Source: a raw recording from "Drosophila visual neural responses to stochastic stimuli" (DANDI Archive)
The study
The authors alter ion channel expression in single cell types of the fruit fly motion-detection circuit and ask how the timing of excitatory and inhibitory inputs relates to the speed tuning of the direction-selective T4 and T5 cells. Tm3 is one of the excitatory inputs to T4.

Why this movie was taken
It is one of many recordings collected to measure the responses of individual cell types to visual stimuli, and was not chosen for what it shows. A living female fly, with RNAi against the potassium channel slowpoke in Tm3, is imaged by two-photon microscopy (930 nm) in the optic lobe. Tm3 axons carry GCaMP6f, which brightens as calcium rises. There is one fluorescence panel. The clip runs from 0 to 59.69 s in 195 frames, each an average of 4 raw frames (about 0.31 s), taken from within a longer recording; times assume the stated 13 Hz, though the series header says 3 Hz. What was shown during the clip is not stored. Horizontal stripes or uniform flicker are probably stray stimulus light. Stored frames appear already motion-corrected, which can leave black margins and jumps; 1 px smoothing, fixed contrast, no bleaching correction. Scale not recorded; orientation may be rotated or mirrored.

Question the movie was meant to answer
How does calcium in Tm3 axons vary over time during a visual-stimulus session when slowpoke is targeted by RNAi?

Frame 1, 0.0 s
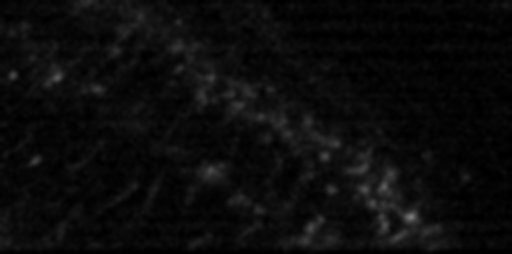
Tm3 neurons carry brightness-increment (ON) signals through the fly's medulla. They receive much of their input from the lamina cell L1, and their axons run inward to presynaptic swellings in the deep medulla, where they release acetylcholine onto T4 dendrites; there the Tm3 processes lie between visual columns rather than being tied to one each (PMC5435463). Depolarisation opens voltage-gated calcium channels in those terminals, so GCaMP6f there gives a slow, filtered report of the drive toward release. Slowpoke is a BK-type potassium channel, opened by voltage and calcium together, that normally helps repolarise the membrane and limit calcium entry. Knocking it down in Tm3 could therefore enlarge, prolong or otherwise retime calcium signals, and so shift the excitation T4 compares with its other inputs.

At this moment the terminals show low, uneven GCaMP6f signal. A broken oblique band of small swellings probably marks an array of terminals within one layer, each patch serving one or a few neighbouring columns, and it is brightest toward one end. Thin processes beside the band are probably axon shafts, and the isolated spots may be varicosities or arbors in another layer. Brightness also depends on indicator expression and focal depth, so one frame cannot separate resting calcium from a weak response; it serves as the reference for what follows.

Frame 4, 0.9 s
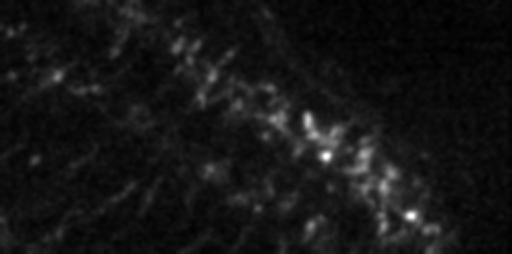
Calcium is rising in many Tm3 terminals of the band, and fastest in the middle of it. Most of the array changes only modestly until 0.6 s, then jumps within one averaged frame. The mid-band terminals rise more than fourfold over the start, the far-end terminals that were already brighter only about twofold. Isolated spots outside the band change much less and one even dims, so added stray light or a uniform gain change cannot explain most of the rise. Some structures also change shape early on, so a small focal shift may contribute.

The likely cause is depolarisation by ON drive, relayed by L1 and other lamina inputs, which opens calcium channels in the terminals and should increase acetylcholine release onto T4. The background, probably stray display light, brightens in the same frame, as an ON stimulus would predict. Terminals along the whole band take part, which suggests a broad depolarisation, but the lead of the middle suggests that columns are not driven equally or that focus favours them. Reduced slowpoke could enlarge or prolong this rise, but that needs control flies to test.

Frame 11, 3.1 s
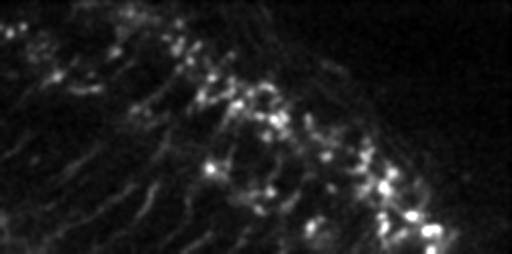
Different groups of Tm3 terminals are now active at different times. Calcium in the mid-band cluster peaks near 1.2 s, falls by 1.5 s and stays low to 2.8 s, apart from a slight recovery at 3.1 s. Terminals on both sides of it brighten instead, gradually from 1.8 s and then more sharply at 3.1 s, most of all at the far end of the band. This weakens my earlier idea of a single depolarisation shared along the band. Column groups probably receive ON drive at different moments, as a spatially varying stimulus would produce, while calcium in the first group is cleared by pumps and buffering once its drive ends.

The late rise also includes axon shafts and spots outside the band, consistent with depolarisation of whole axons. But shafts and faint outer fibres also come into view, so a focal shift probably contributes and could itself dim the mid-band cluster. The decay alone says nothing about slowpoke.

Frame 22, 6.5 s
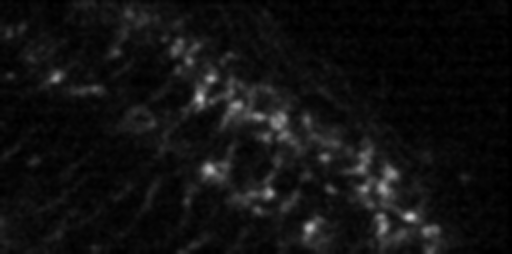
Calcium stays raised but fluctuating in the Tm3 terminals until 5.8 s, then falls across the array. Terminals along the band dim and recover together, lower at 3.7 and 4.9 s and higher at 4.3, 4.6 and 5.8 s, without an evident travelling sequence. Both dips coincide with the darkest moments of the background, which is probably stray light from the fly's display, so Tm3 is probably following a flickering stimulus. At 5.8 s the background turns steady and striped, as it was at the start, and calcium drops from the next frame: by 6.5 s the terminals have lost about half of their elevation. Once flicker stops driving Tm3, calcium channels would close and pumps and buffers could clear calcium this fast, reducing acetylcholine release onto T4.

Tissue stays within about a pixel throughout and most swellings dim in place, so motion explains little of the fall, although a small ring replacing a branched arbor inside the band suggests a slight change of focal depth. Some isolated swellings fade less, so a simple gain change does not fit. The shared swings weaken my earlier idea of column groups driven at different moments. Without controls, neither the swings nor the fall can be assigned to slowpoke loss.

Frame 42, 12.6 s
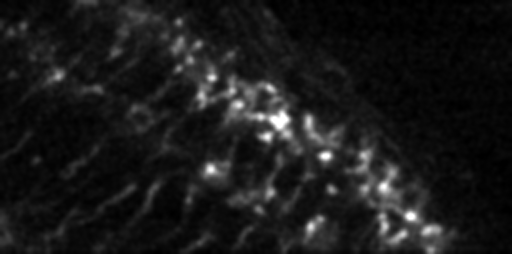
Calcium in the Tm3 terminals sinks to a trough of about two seconds and then surges across the array. GCaMP6f signal keeps falling from 6.5 to 8.6 s and stays low through 10.5 s, yet much of the same terminal pattern remains faintly recognisable in place, as clearance of calcium rather than loss of focus predicts. The background stays steady and striped throughout the trough, at about the mean level it has when it flickers. Tm3 is therefore probably quiet because the light is constant, not because it is dark; fast ON cells such as Tm3 respond to change and let their response decay under constant light (PMC7069908).

From 11.1 s the background fluctuates again, dark and then bright, and by 11.7 s the terminals and axon shafts have brightened together, consistent with depolarisation of whole axons. The far-end cluster is strong first, while the mid-band cluster climbs further by 12.6 s. This could reflect different column timing, although some shape changes leave room for small focal shifts. An isolated swelling outside the band changes less, arguing against a uniform gain change. The surge should raise acetylcholine release onto T4, but whether slowpoke loss enlarges it remains untested here.

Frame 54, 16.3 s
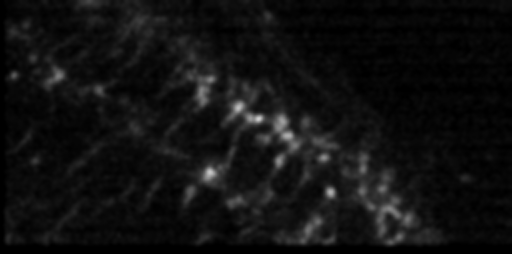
Calcium in the Tm3 terminals holds a high, fluctuating plateau after the surge, then starts to fall. GCaMP6f signal is strong at 13.2 s, dips at 13.8 s, largely recovers by 14.5 s and is lower at 15.1 and 15.7 s. The dip at 13.8 s and the decline that begins at 14.8 s coincide with dark moments of the flickering background light, and the same swellings and shafts stay recognisable, so these are probably real calcium changes following the stimulus. GCaMP6f usually decays within a second, so the plateau implies repeated calcium entry, probably from successive brightenings. Slowpoke loss could prolong that entry, but only controls could show it.

The background turns steady and striped at 16.0 s, and calcium drops sharply by 16.3 s, as it did about 10 s before, so flicker drive has probably ended. The size of this drop is harder to read. The far-end terminals fade and change shape, the ring-shaped profile inside the band nearly disappears, and one isolated swelling brightens. Together with the motion-correction margin, this suggests that the fly's brain moved and a different depth was sampled, so the drop mixes calcium clearance with motion.

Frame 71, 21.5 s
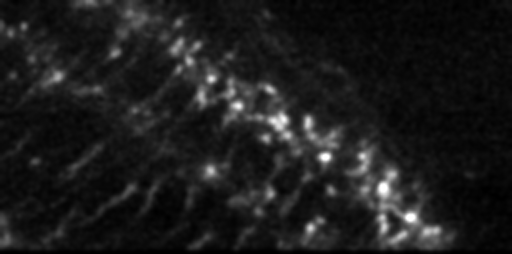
Calcium in the Tm3 terminals drains to a second trough, then surges across the array. GCaMP6f signal keeps falling from 16.3 to 18.2 s while the terminal pattern stays faintly recognisable, so the drop at 16.3 s was in large part the start of real calcium clearance. Terminals stay low, with a slight recovery, until 20.6 s. By 21.5 s those along the whole band and many axon shafts have brightened, while small isolated spots change little, which argues against a uniform gain change.

Rises near 0.9, 11 and 21 s, each followed by several seconds of high calcium and then a low phase, fit a roughly 10 s cycle. The background light follows the same cycle: steady while calcium is low, fluctuating while it is high, with nearly the same average. A repeated stimulus alternating constant light with flicker is therefore probable, rather than light with darkness, and acetylcholine release onto T4 should rise in each flicker phase. Such a cycle would set the overall timing whatever slowpoke loss does; control flies would show any effect on amplitude or decay.

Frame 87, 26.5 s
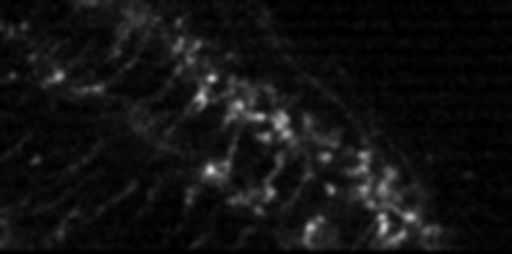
Calcium in the Tm3 terminals holds a high plateau for about four seconds, then falls sharply. GCaMP6f signal stays strong along the band from 21.5 to 25.5 s, with a modest dip at 23.1 s, and much of it is gone by 26.5 s. Sustained entry through calcium channels under continued ON drive would produce this plateau, and pumps and buffers could clear the terminals this fast once the drive stops.

The fall comes about 10 s after the one at 16.3 s and 20 s after the one at 6.5 s, which strengthens the case for a repeating stimulus with high and low phases of roughly 5 s. Faint background stripes at 26.5 s may be stray display light.

The loss is uneven: the brightest outer swellings fade most, while varicosities and arbors inside the band keep more signal. Arbors in another layer may clear calcium more slowly, but the ring-shaped profile is lost and a thin outer fibre sharpens, so a focal shift probably contributes.

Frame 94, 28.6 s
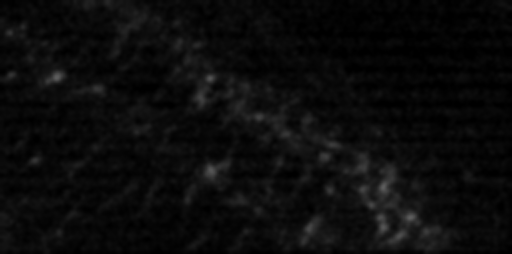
Calcium in the Tm3 terminals keeps draining toward a third trough, at about the time expected from the troughs near 8.6 and 18.2 s. The terminals just inward of mid-band still hold most of their 26.5 s GCaMP6f signal at 26.8 s, although that is already about half of their plateau, and then dim steadily to near background by 28.6 s. Axon shafts fade with them. Most terminals stay recognisable as they dim, so falling calcium explains this better than lost focus. An isolated swelling outside the band loses proportionally less, which argues against a simple gain change.

The varicosities and arbors inside the band that were still bright at 26.5 s now fade too, so they probably clear calcium later rather than retain it. With the flicker drive probably gone, pumps and buffers would be removing the calcium accumulated during the plateau, and acetylcholine release onto T4 should fall. The slow tail lasts about one to two seconds. Residual depolarisation, slow extrusion after a large load and indicator lag could all explain it. Tm3 axons targeted by RNAi against another channel, cacophony, show tails of similar length in recordings of the same kind, so the tail need not reflect slowpoke loss.

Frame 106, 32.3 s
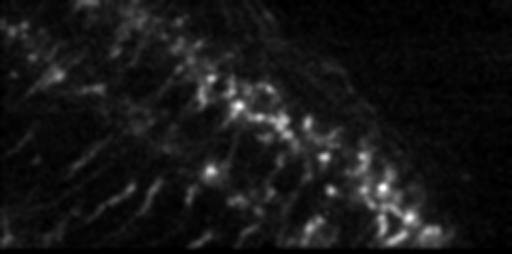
Calcium in the Tm3 terminals bottoms out and then climbs for a fourth time. GCaMP6f signal is lowest from 29.5 to 30.5 s, lifts along the band and in the axon shafts by 31.1 s, pauses at 31.7 s, and rises most steeply from there to 32.3 s. This onset falls about 10 s after the one near 21 s, so a repeating stimulus is now the best explanation. The pause comes as the flickering background light darkens, and calcium resumes its climb as the light returns, so calcium entry probably builds up across successive brightenings, with indicator lag contributing. Renewed acetylcholine release onto T4 should accompany it.

Small isolated spots outside the band fade while the terminals brighten, arguing against a uniform gain change. Wide margins during the trough shrink as the signal rises, so brain motion probably deepens the minimum and helps shape the climb. Background stripes persist through the whole trough at a steady level; if they are display light, my suggestion of a dark phase in the screen is wrong, and constant light that no longer drives Tm3 fits better. Slowpoke's contribution remains untested.

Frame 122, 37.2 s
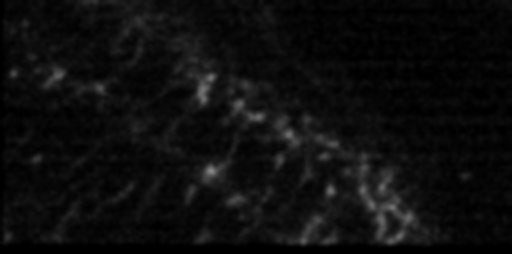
Calcium in the Tm3 terminals completes a fourth high phase and falls again. GCaMP6f signal stays high along the band from 33.2 to 34.8 s, as continued calcium entry would produce, eases by 35.7 s as the background light darkens, and drops steeply from 36.3 to 37.2 s. This is again about 10 s after the previous fall, so stimulus-locked drive remains the best explanation, with pumps and buffers clearing calcium once entry stops.

Mid-band terminals dim first, while far-end ones hold much of their signal until 36.3 s. This order differs from the last fall, so it weakens my idea that some varicosities inherently clear calcium later; drive or focus may set the sequence. At 37.2 s the brightest far-end swellings give way to thin outlines and the margin shifts, so brain motion probably exaggerates the final loss.

Background stripes return at 36.0 s, just before the steep fall, and the background then stops fluctuating without becoming darker on average. If this is display light, the low phase is constant light, and Tm3 falls quiet because the light stops changing.

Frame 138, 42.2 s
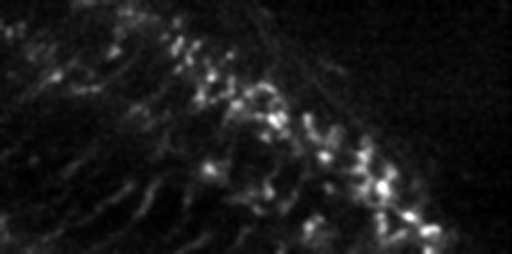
Calcium in the Tm3 terminals drains to a fourth trough and then surges for a fifth time. GCaMP6f signal reaches its floor by 37.8 s and stays level there for nearly three seconds, to 40.6 s. It rises along most of the band by 41.2 s, slips back at 41.5 s when the background is darkest, and climbs further by 42.2 s as the background brightens. The onset again comes about 10 s after the last, and this hesitation matches the light itself, strengthening the case that the stimulus drives Tm3.

Axon shafts brighten by 41.2 s but add nothing afterwards, while many terminals keep brightening. Depolarisation therefore probably reaches whole axons, with calcium entry accumulating more at release sites, which should raise acetylcholine release onto T4. Mid-band swellings are already strong when the far-end ones are still climbing, opposite to the surge near 11.7 s, so no fixed column order is evident.

One small swelling stays dim beside a strongly brightening neighbour, arguing against a gain change, though a margin shift suggests brain motion contributes. Background stripes vanish as calcium rises; if they are display light, the screen changed from constant to flickering at onset. Slowpoke's effect remains untested.

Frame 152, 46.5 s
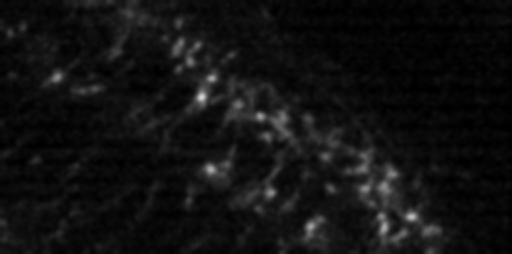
Calcium in the Tm3 terminals holds a fifth high plateau for about four seconds, then falls abruptly. GCaMP6f signal fluctuates but shows little overall decline along the band through 45.8 s, so drive and calcium entry probably continue with little net adaptation. By 46.5 s mid-band and far-end terminals have dimmed together, about 10 s after the previous fall, again fitting stimulus-locked drive that ends while pumps and buffers clear calcium. Acetylcholine release onto T4 should drop with it.

The ring-shaped profile and many shafts stay faintly recognisable, favouring real clearance, though altered outlines in the mid-band cluster leave room for a small focal shift. Some inner varicosities and one band terminal keep more signal, as some inner structures did at 26.5 s, so slower local clearance remains possible. Background stripes are faintly back by 45.8 s, while terminals are still bright; if they are display light, the screen changed just before calcium fell. Slowpoke's effect still needs controls.

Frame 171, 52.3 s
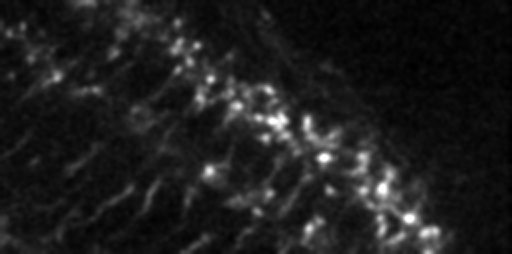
Calcium in the Tm3 terminals drains to a fifth trough and then surges for a sixth time. GCaMP6f signal drops steeply by 47.4 s, drains more slowly to about 49.2 s and stays low at 50.5 s. Pumps and buffers probably remove most of the load quickly once entry stops, leaving a slow tail. Inner varicosities fade too, so they show no lasting retention.

By 51.4 s mid-band terminals and many toward the far end have brightened strongly. Those at the opposite end and the inner varicosities lag, rising clearly only by 52.3 s. Columns may receive ON drive at slightly different times, as a spatially structured stimulus would produce, or differ in response speed. Faint shafts and swellings at 50.5 s brighten in place, favouring real calcium entry over refocusing.

Onset again comes about 10 s after the last, and background stripes vanish with it, supporting stimulus-locked drive that should raise acetylcholine release onto T4. Slowpoke's contribution still needs controls.

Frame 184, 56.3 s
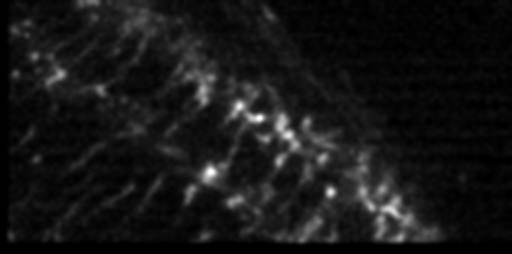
Calcium in the Tm3 terminals holds a sixth high plateau and then begins to fall. GCaMP6f signal stays high but uneven along the band: it peaks at 53.8 s, dips by 54.5 to 54.8 s when the background light is dark, and partly recovers by 55.1 to 55.7 s, with terminal shapes preserved. That pattern fits calcium entry following a flickering stimulus better than progressive adaptation, since the plateau shows little net decline.

The background turns steady near 56.0 s, and the drop at 56.3 s comes on schedule, about 10 s after the last, so the flicker drive has probably ended, with acetylcholine release onto T4 falling. Its size is unreliable, however: margins shift, the ring-shaped profile is lost, far-end swellings become thin outlines, and one small inner swelling brightens while its neighbours dim. Brain motion has probably brought another depth into focus, so this frame cannot show clearance speed or any effect of slowpoke loss.

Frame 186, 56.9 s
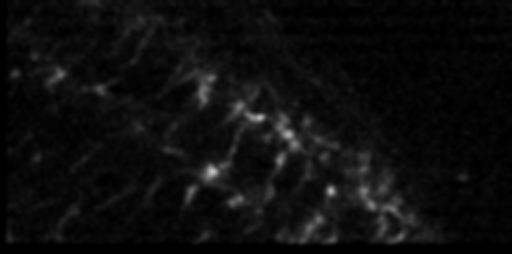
Calcium keeps draining from the Tm3 terminals, and this time the fall is easier to trust. GCaMP6f signal drops in both steps, to 56.6 and then 56.9 s, along the whole band and in most axon shafts, while most swellings and branches dim in place. The scheduled fall I could not judge at 56.3 s therefore probably includes real clearance: drive has weakened, calcium entry has dropped, and pumps and buffers are removing the load, so acetylcholine release onto T4 should be falling.

The loss is uneven. Far-end terminals and small side swellings fade most, while the round swelling inside the band and the large inner varicosity stay relatively bright. That argues against a simple gain change and again fits slower local clearance or higher resting signal there. A few thin processes sharpen as others fade, so a small focal shift may still contribute. A fall within about half a second is compatible with GCaMP6f decay and shows no obvious prolongation, but only controls could reveal a slowpoke effect.

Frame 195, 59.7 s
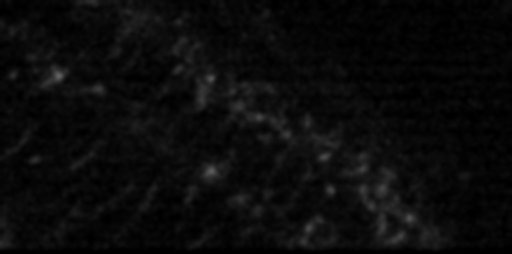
Calcium in the Tm3 terminals drains into a sixth trough, on the roughly 10 s schedule of the earlier ones. GCaMP6f signal barely changes to 57.2 s, when some far-end terminals even recover, probably because the brain moves back toward its usual position. It then drops by 57.8 s, reaches the floor by 58.5 s and stays level to 59.7 s. Terminals along the band and the shafts joining them dim largely in place, so pumps and buffers are probably removing calcium after flicker drive ended, and acetylcholine release onto T4 should be low. The background remains steady and striped.

The whole decline spans about two and a half seconds, longer than the first half-second suggested. Residual drive, slow extrusion or the motion at its start could produce this tail. Tm3 axons with cacophony targeted instead of slowpoke take a similar time to settle in recordings of the same kind, so the tail is not evidence for slowpoke loss; only unmanipulated controls could show an added effect.

The round swelling inside the band now fades strongly, and the large inner varicosity dims in about the same proportion as the band, so neither shows lasting retention. An isolated swelling stays relatively bright, consistent with higher resting calcium or more indicator there.

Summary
Tm3 neurons carry ON (brightness-increment) signals to T4. Depolarisation opens calcium channels in their terminals, so GCaMP6f there reports, slowly and indirectly, the drive toward acetylcholine release. Over this minute, calcium in the terminal array cycled every 10 s. Rises began near 0.9, 11, 21, 31, 41 and 51 s. High phases lasted about five seconds, with fluctuations and brief dips. Falls were half complete near 6.4, 16.5, 26.5, 36.7, 46.4 and 56.6 s, and troughs followed. Axon shafts joined the rises, so whole axons probably depolarised, while many terminals brightened further. The background, probably stray display light, was steady in low phases and fluctuated in high ones around almost the same average, so Tm3 probably answered flicker and rested under constant light. Pumps and buffers presumably cleared calcium after each fall. Troughs at 28.6 and 59.7 s resemble the start, so little calcium or bleaching accumulated visibly. Brain motion exaggerated some changes, notably around 16.3, 30.5, 37.2 and 56.3 s.

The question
The movie answers it partly. Calcium in these slowpoke-RNAi Tm3 axons varied in a repeating, mostly array-wide cycle of roughly 5 s high and 5 s low, with plateaus about three to three and a half times the troughs. The contrast between 12.6 s and 0.0, 28.6 or 59.7 s shows its extent, and 46.5 s catches a fall in progress. The cycle is set by the stimulus: a cacophony-RNAi fly recorded over the same stretch of its session shows the same light sequence and the same calcium cycle one frame later, and even the fluctuations within high phases agree (r about 0.77). Five other Tm3 recordings, two with slowpoke and three with cacophony targeted, also alternate over about 10 s. Falls ended with a slower tail of about one to two seconds, but two of the three cacophony flies show similar tails. Without unmanipulated flies or proof of knockdown, neither amplitude, plateau nor tail can be assigned to slowpoke loss. Absolute times depend on the assumed 13 Hz.

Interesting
1. Tm3 calcium is low under steady light (28.6 s) and high under fluctuating light of similar mean (12.6 s), and it dips when the light darkens (3.7, 13.8, 41.5 s). I am confident of the association, and fairly sure it is band-pass, ON-rectified drive, since Tm3 responses to a constant step decay in other work (PMC7069908). Whether the pattern is uniform or spatially structured is unknown. Aligning stimulus records with calcium in each terminal would show it.

2. Terminals hold calcium high for about five seconds. Repeated brightenings, each renewing calcium entry before GCaMP6f has decayed, are the likeliest reason, though prolonged entry after slowpoke loss could add to it. The very brightest terminals saturate the display, so their true peaks are hidden. Matched controls given single flashes, with voltage imaging, would separate these.

3. Isolated swellings outside the band keep half or more of their signal in troughs (28.6, 59.7 s), whereas terminals in the band and the large inner varicosity keep about a third or less. Higher resting calcium, more indicator or weaker visual drive could explain the isolated ones. Confidence is moderate, since focus shifts. A calcium-insensitive red marker and volumetric imaging would distinguish these and identify their layer.

